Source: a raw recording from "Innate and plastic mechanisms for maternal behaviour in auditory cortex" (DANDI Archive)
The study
Isolated mouse pups emit ultrasonic distress calls, and virgin females can learn to retrieve them while co-housed with a mother and litter. The authors imaged calcium in excitatory or inhibitory neurons of female auditory cortex during tones, pup calls and tempo-morphed calls, asking how much call sensitivity is innate and how experience and oxytocin shape it.

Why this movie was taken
It is one of many recordings collected to compare sound responses before and during co-housing; nobody chose it for what it shows. This virgin female was co-housed and imaged in vivo 24 h after first retrieving pups. Pure tones in half-octave steps were played; sound times are not stored. Two-photon imaging shows a calcium indicator (type not recorded) in inhibitory neurons; a cell brightens as calcium rises with firing. Genotype is listed as C57BL/6. One grey panel, fixed contrast, scale not recorded, possibly rotated or mirrored. The clip is an excerpt (raw frames 261-494 of 1450), 230 frames over 58.62 s, about 0.26 s apart. A 5-frame running mean (1.3 s) and light spatial smoothing blur fast changes. Motion and bleaching are uncorrected; fine flickering grain is photon noise.

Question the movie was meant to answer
Do inhibitory neurons in auditory cortex change in brightness while tones are played, and if so, which ones and when?

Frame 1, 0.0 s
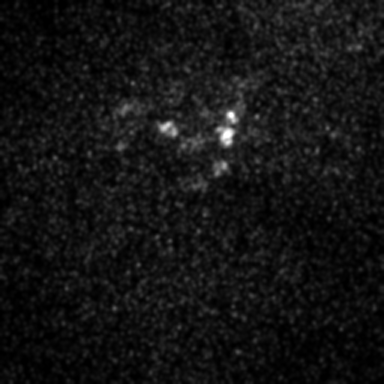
The cells in view are inhibitory neurons of auditory cortex, a sparse minority that release GABA onto excitatory neurons and each other. In other work, tones reach them through thalamic and local excitatory input, and their firing shapes the size and frequency selectivity of excitatory responses (PMC4668086). Spikes open voltage-gated calcium channels, so the indicator brightens within a fraction of a second and fades more slowly as calcium is cleared. This female began retrieving pups a day earlier. Half-octave tones probe which interneurons respond to which frequencies, the baseline against which co-housing could have changed inhibition.

At this moment only a few cells stand above a dim field: a brilliant, closely apposed pair (one large body, one small, perhaps a small soma or a process), a separate bright cell across from them, a dimmer cell beside the pair, and several faint patches that are probably weakly labelled or out-of-focus cells and neuropil. That sparseness fits an interneuron-restricted label, though patchy expression would look the same. Brightness in one frame cannot separate firing from high indicator content or an unhealthy, calcium-loaded cell. Only rises and falls from each cell's own baseline will tell, and without sound times they cannot be assigned to particular tones.

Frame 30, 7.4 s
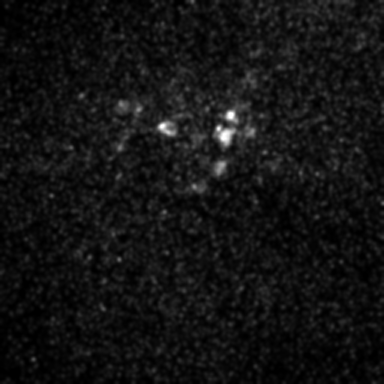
One dim structure, a patch on the far side of the pair, probably raises its calcium near the end of these seven seconds, while the brighter inhibitory neurons stay roughly steady. The patch lies close to background until about 5.5 s, then triples its signal by 6.7-7.2 s and is still high at 7.4 s. That is well beyond photon noise, and a weakly labelled interneuron starting to fire would look like this. The tissue also moved sideways by under a tenth of a soma width near 5 s and returned before the patch peaked, so a small accompanying depth change remains possible.

The bright pair and the dimmer cell beside it stay within the noise. The separate bright cell is about a quarter dimmer than usual near 1 s and about a fifth brighter from 2.5 to 5 s, swings at the limit of what noise alone could produce, so firing there is unproven. A faint cell between it and the pair shows weakly near 6-7 s, also within noise.

The separate cell often shows a bright rim around a darker centre, probably indicator excluded from the nucleus. That makes an unhealthy, indicator-filled cell less likely there; the solid-looking pair remains undecided.

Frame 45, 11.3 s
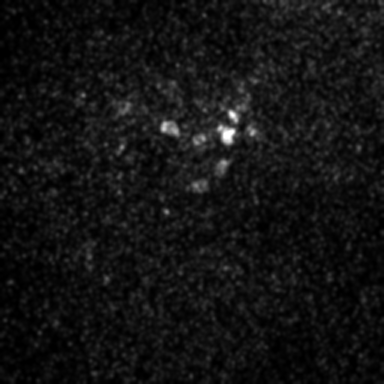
Two dim inhibitory structures appear to gain calcium together here. The patch beyond the pair falls to a third of its 7 s level by 8.7 s, then climbs back and holds near that level from about 10.5 to 11.3 s. Over the same seconds a faint cell between the separate bright cell and the pair rises about 2.5-fold from its low near 9 s, and by 10.8-11.3 s it stands out as a small body, at times ring-like. The patch's rise is clearly larger than photon noise; the middle cell's is only just so. Short bursts of spikes, driven by shared excitatory input or arising independently, could do this, with the averaging stretching the onsets.

Movement is the main rival, because the tissue drifts sideways by up to about a tenth of a soma width from 8 s onward, and a depth change could come with it. The bright cells give that no independent support: the separate cell's altered edge, the dimmer cell's fading and the narrowing of the pair's smaller member are no larger than photon noise would produce in unchanging cells. The bright neurons therefore show no response, and any firing here belongs to the dim ones.

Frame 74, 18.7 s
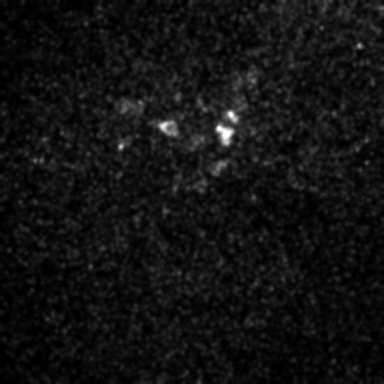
The middle interneuron and the patch beyond the pair lose their calcium signals more slowly than a single short burst would predict, and both return once on the way down. The middle cell fluctuates but is still as bright at 13.1 s as at 11.3 s, falls by 14 s, reappears as a compact body at 14.8-15.6 s and is near background by 16.6 s. The patch drops by about a third after 11.5 s, stays well above its starting level, rises again at 15.4-15.9 s and reaches background only by 18.2 s. At 15.4-15.6 s a third structure, a patch beside the pair's smaller member, roughly doubles as well.

Three dim structures brightening within the same second could reflect shared excitatory input or a brief depth change that brings them nearer focus. The two patches exceed photon noise, while the middle cell alone would not. No tone can be assigned.

The pair and the separate cell keep a steady signal through the 15 s event, which limits it to dim members of the population. The dimmer cell and the faint cell beyond it sink to their lowest around 18-19 s, but within the range noise allows, so this is no evidence of reduced firing.

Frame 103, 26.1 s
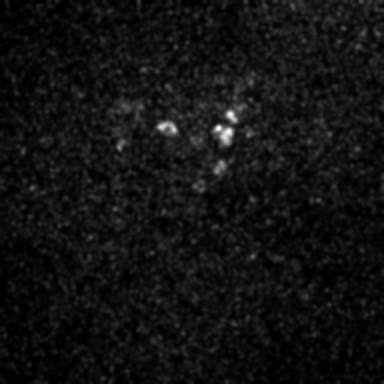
The inhibitory neurons show no strong calcium response here, only weak, brief candidates in the dim cells. The patch beyond the pair roughly doubles around 21.0 s, barely beyond noise, is back near background by 22.5-24.3 s, and rises slightly again at 25.3-25.6 s. The interneuron between the pair and the separate cell returns weakly from 24 s, is clearest at 25.1-25.3 s and fades by 26.1 s. Only the second, smaller rise of the patch falls in step with it, so a common excitatory input is neither supported nor excluded; these 25 s changes lie within noise.

The dimmer cell recovers around 23 s, as expected if its earlier low was noise and not a lasting drop in firing.

At 26.1 s the pair's larger body dips by about a sixth and shows a greyer interior beside its small bright lobe, while the separate cell loses its lower rim. Both changes are small enough for chance variation in photon number, so they reveal neither falling calcium nor a depth change, and they leave open whether the pair is simply rich in indicator or unhealthy.

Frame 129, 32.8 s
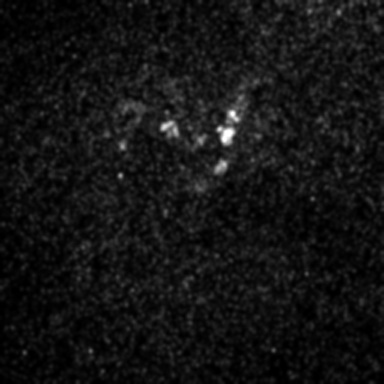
The separate bright cell brightens by about a third between 27 and 29.5 s and returns to its usual level by about 30.7 s, the largest change among the bright inhibitory neurons in this interval. A modest burst of firing could produce a rise and fall of this length, but the peak is only just beyond what photon noise allows. Faint patches on the cell's far side brighten near 30 s as well, so shared input or a slight depth change could be involved. The pair's larger body regains its usual brightness by about 27 s and shows no matching rise, so there is no response across the population.

The patch beyond the pair sinks to its lowest level of the clip so far from about 27.5 s, showing that its earlier signal was not a fixed resting glow. The interneuron between the pair and the separate cell gives only traces until a compact spot appears at 32.8 s, still within noise. The separate cell's loss of its lower rim at that moment is also within noise and cannot decide whether the tissue moved.

A faint streak runs from the pair's smaller member away from the larger body. It is possibly a dendrite passing through the plane, though neuropil could look alike; its visibility does not show dendritic calcium entry.

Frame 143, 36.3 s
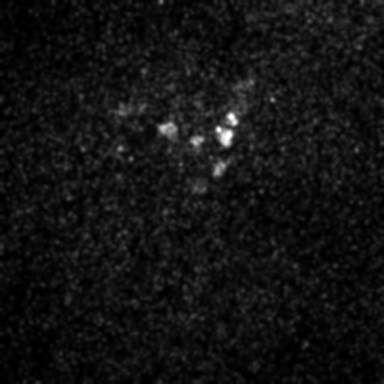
The interneuron between the separate bright cell and the pair raises its calcium again, or moves better into focus. It is nearly lost at 33.8 s, doubles by 34.6 s and builds to a compact body at 35.8-36.3 s, about three times its 33.8 s level and its strongest appearance so far. This exceeds what photon noise would produce. A short run of spikes could build it over about two seconds, with the averaging slowing the apparent onset.

Movement is still a rival, because the cells shift sideways together by about a tenth of a soma width between 33 and 36 s and could change depth at the same time. Against a depth change, the pair and the separate cell show no alteration of shape or brightness beyond noise; the separate cell's fuller look and the clearer lobe on the pair's larger body fall within it. A small depth change could still affect a dim, out-of-plane soma more than bright cells in focus, so the point is not settled.

The faint cell beyond the dimmer one looks ring-like at 34.0-35.1 s without brightening beyond noise, and the patch beyond the pair stays low. Any firing was therefore confined to the middle interneuron.

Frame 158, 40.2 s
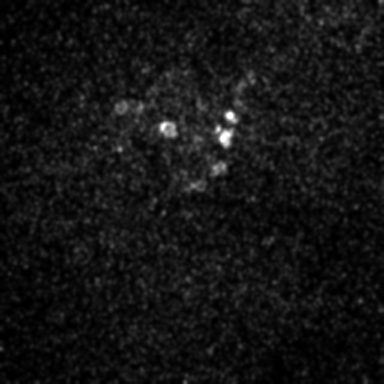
The interneuron between the separate bright cell and the pair loses its calcium signal in two steps. It falls by almost half between 36.3 and 36.9 s, returns to about four fifths of its peak at 37.6-38.1 s, and sinks to background by 39 s. Two brief bursts, each followed by calcium clearance, would give this pattern; in other mice of this study, interneuron signals halve about 0.5-2.3 s after their peaks, so such a quick fall is not too fast for firing. The tissue also slides back by less than a tenth of a soma width between 36 and 37.5 s, so part of the first drop could come from movement, and photon noise adds its own jitter to so dim a cell.

The other inhibitory neurons give no clear response. The separate cell's ring, the rounder outline of the pair's smaller member and the patchiness of the dimmer cell are no greater than noise in unchanging cells. Faint patches on the separate cell's far side look ring-like at 40.2 s, again without a secure rise. The pair's larger body stays bright and steady, so there is still no sign of a shared tone response.

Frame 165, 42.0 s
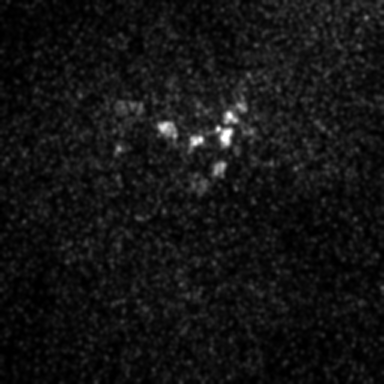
At least two inhibitory structures brighten almost together, the strongest event so far. The interneuron between the separate bright cell and the pair climbs from a trace at 40.2 s to about three times its usual level at 41.2-42.0 s. The patch beside the pair's smaller member, on the side away from the larger body, starts at the same time or a fraction of a second earlier and also nearly triples, peaking at 41.2 s. Both far exceed photon noise. The separate cell brightens by about a quarter at 41.2 s and the patch beyond the pair doubles, each only just beyond noise. A sudden change would be stretched into about this ramp by the averaging, so near-synchronous spike bursts driven by a shared excitatory input are plausible.

A quick depth change that brought several dim structures nearer focus could look similar. The tissue hardly moves sideways here, and the pair and the dimmer cell keep their shapes and brightness to within noise, so nothing independent supports movement, though a depth change without sideways shift cannot be excluded. The pair's larger body does not take part: whatever excited the others did not raise it visibly, though its near-white core could hide a modest rise. The patch may be a separate soma or a neurite of the smaller member.

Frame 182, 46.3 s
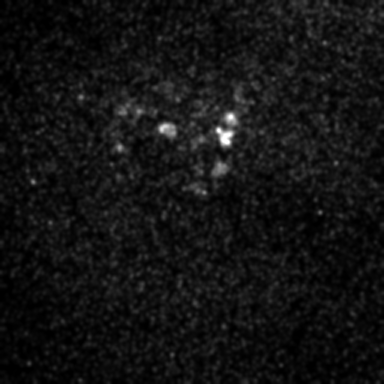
The interneuron between the separate bright cell and the pair loses its calcium signal in two stages, which suits firing followed by clearance. It drops by about 40% between 42.0 and 42.5 s, holds a shoulder until about 43.5 s, and sinks to a trace by 44.8 s. Pumps and buffers could produce such a fall after a strong burst, with a few later spikes keeping the shoulder up; interneurons in other mice of this study lose half their signal over similar times. A cell flicking out of focus could also give the first drop.

The patch beside the pair's smaller member fades too, from its 41-42 s peak to about half by 43.3 s, but then stays moderately raised until about 45 s and reaches background by 46.3 s. Its slower return means the two did not simply share one depth change, unless the tissue settled unevenly.

The separate cell stays near or slightly above its usual brightness, and the pair's larger body and side lobe stay bright. Their notches, rings and outlines, like those of the dimmer cell, vary no more than photon noise allows and say nothing about continuing movement. If this was firing, it involved the middle interneuron and its partner near the pair, and no tone can be assigned.

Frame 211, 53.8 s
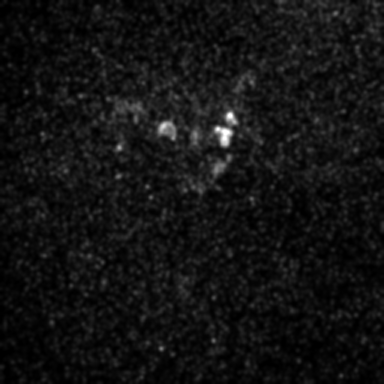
The inhibitory neurons settle back to near-baseline calcium, with no clear transient or shared response over these seven seconds. The interneuron between the separate bright cell and the pair fluctuates as a weak patch from 47.6 s onward, with small peaks near 48, 49.5 and 52 s that reach only about half its 42 s brightness. These lie at the edge of what photon noise produces, so they could be occasional spikes or resting indicator fluorescence, and should not be counted as firing. The patch beyond the pair shows a slight bump at 48 s, and the patch beside the smaller member falls to its lowest level near 53 s, so its 41 s brightening did not last.

The separate cell alternates between a ring around a dark nucleus and wedge-like or open outlines, and at 53.8 s the dimmer cell is faint and stretched toward the pair. These changes stay within noise for cells of unchanged shape, so neither movement nor an exposed dendrite can be read from them. The pair stays bright and steady, though near-white display could hide a modest rise.

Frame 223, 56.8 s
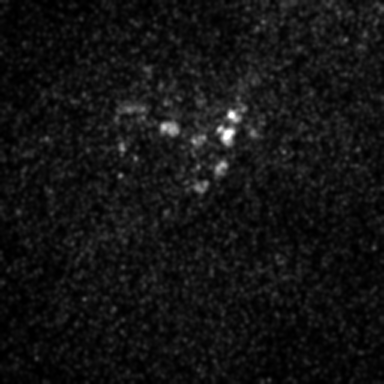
The faint cell beyond the dimmer one probably raises its calcium for the first time. It is diffuse at 53.8 s, nearly doubles into a compact body by 55.0-55.8 s, dips at 56.6 s and is climbing again at 56.8 s. The first rise already exceeds photon noise and anything this cell had done before, so a short burst of spikes is a fair explanation. The dimmer cell next to it keeps its brightness within noise; its change from a stretched to a ring-like outline is also within noise and does not show the plane moving.

The interneuron between the pair and the separate cell begins to return from about 56 s and stands out by 56.8 s, when the patch beyond the pair has also doubled. The tissue shifts sideways by just under a tenth of a soma width over that last second, much as it was displaced at 11 s when the same two rose together, so movement could contribute. A similar displacement near 33 s left the patch dark, however, which makes displacement an incomplete explanation. The separate cell is brighter near 55 s, within noise, and has dimmed again by 56.8 s. The pair stays bright, so this is at most a response of dim members of the population.

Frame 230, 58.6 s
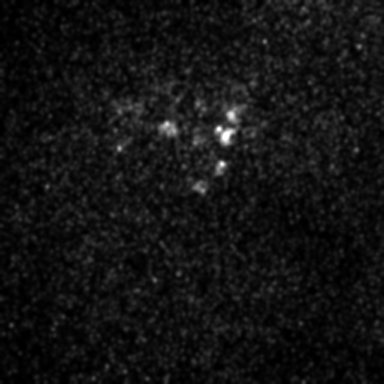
Three dim inhibitory structures reach a peak together as the clip ends. At 57.3-57.6 s the faint cell beyond the dimmer one climbs to about 2.6 times its usual level, its highest of the clip. The interneuron between the pair and the separate cell roughly doubles, and the patch beyond the pair does the same. All three exceed photon noise and fade from about 57.9 s; the middle cell is a trace by 58.6 s while the faint cell is still raised. Near-synchronous spike bursts with calcium then being cleared would look like this, as would a brief depth change, since the tissue slides back sideways by about a tenth of a soma width over the same second.

The bright cells do not join in. The pair's larger body is slightly lower than usual, within noise, and the separate cell returns from an ordinary small peak. A compact spot at one end of the dimmer cell at 58.1-58.6 s is also within noise and needs no local calcium entry.

Over the whole clip, the middle interneuron's rise at 41-42 s, joined by the patch beside the pair's smaller member, remains the best candidate for firing, with this event next. Without sound times, neither tone responsiveness nor its absence can be concluded, nor any effect of co-housing.

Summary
Auditory cortical inhibitory neurons receive thalamic and local excitation and release GABA, which in other work shapes the size and selectivity of excitatory responses (PMC4668086). Spikes let in calcium, which brightens the indicator until pumps and buffers clear it. Here a few interneurons stood above a dim field for 58.6 s. Brief rises occurred mainly in the dim ones, sometimes two or three together, while the brightest stayed steady.

The closely apposed pair and the dimmer cell beside it varied no more than photon noise. The separate bright cell rose by about a quarter to a third near 4, 29 and 41 s, at or just beyond the limit of noise. Its changing rings and wedges are what photon noise gives in an unchanging cell and are not evidence of movement.

The interneuron between them changed most. It rose near 36, 41-42 and 57 s, more weakly at other times, and fell back each time. At 41-42 s it reached about three times its usual level, fell by about 40% in half a second and was a trace by 44.8 s. A patch beside the pair's smaller member nearly tripled at the same time. The patch beyond the pair rose near 7, 11, 15 and 57 s, and the faint cell beyond the dimmer one near 55 and 57 s.

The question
Partly, for brightness changes; not at all for tones. Four dim structures rise beyond photon noise: the middle interneuron (36, 41-42, 57 s), the patch beyond the pair (7, 11, 15, 57 s), the patch beside the smaller member (15, 41 s) and the faint cell (55-58 s). The 41-42 s event is the best candidate for firing; interneurons in other mice of this study lose half their signal in about 0.5-2.3 s, similar to its fall. Sideways movement was at most about a tenth of a soma width and almost absent at 41-42 s, but depth changes cannot be excluded. Near-white display could hide modest rises in the pair. Without sound times, no change can be tied to a tone, and the pair's steadiness does not show unresponsiveness. One session cannot show an effect of co-housing.

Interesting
1. The middle interneuron and the patch beside the pair's smaller member brightened together at 41 s. They could share an excitatory input, or both could have moved toward focus. Confidence is moderate that the rises are real and low for the cause. Motion-corrected traces, a calcium-insensitive second fluorophore and logged tone times would test this.

2. The faint cell, the middle interneuron and the patch beyond the pair peaked together at 57.3-57.6 s. The tissue was sliding sideways then, so firing is less certain than at 41 s. A similar displacement near 33 s did not raise the patch beyond the pair. The rest of the recording, aligned to sound times, would show whether the grouping recurs.

3. The pair stayed bright throughout, with a small lobe on its larger body. The persistence is clear; its cause is not. Sustained firing, high indicator content or calcium overload are all possible, and the lobe could be a proximal dendrite or another soma. A depth stack, targeted recording and post hoc staining for parvalbumin and somatostatin would help.

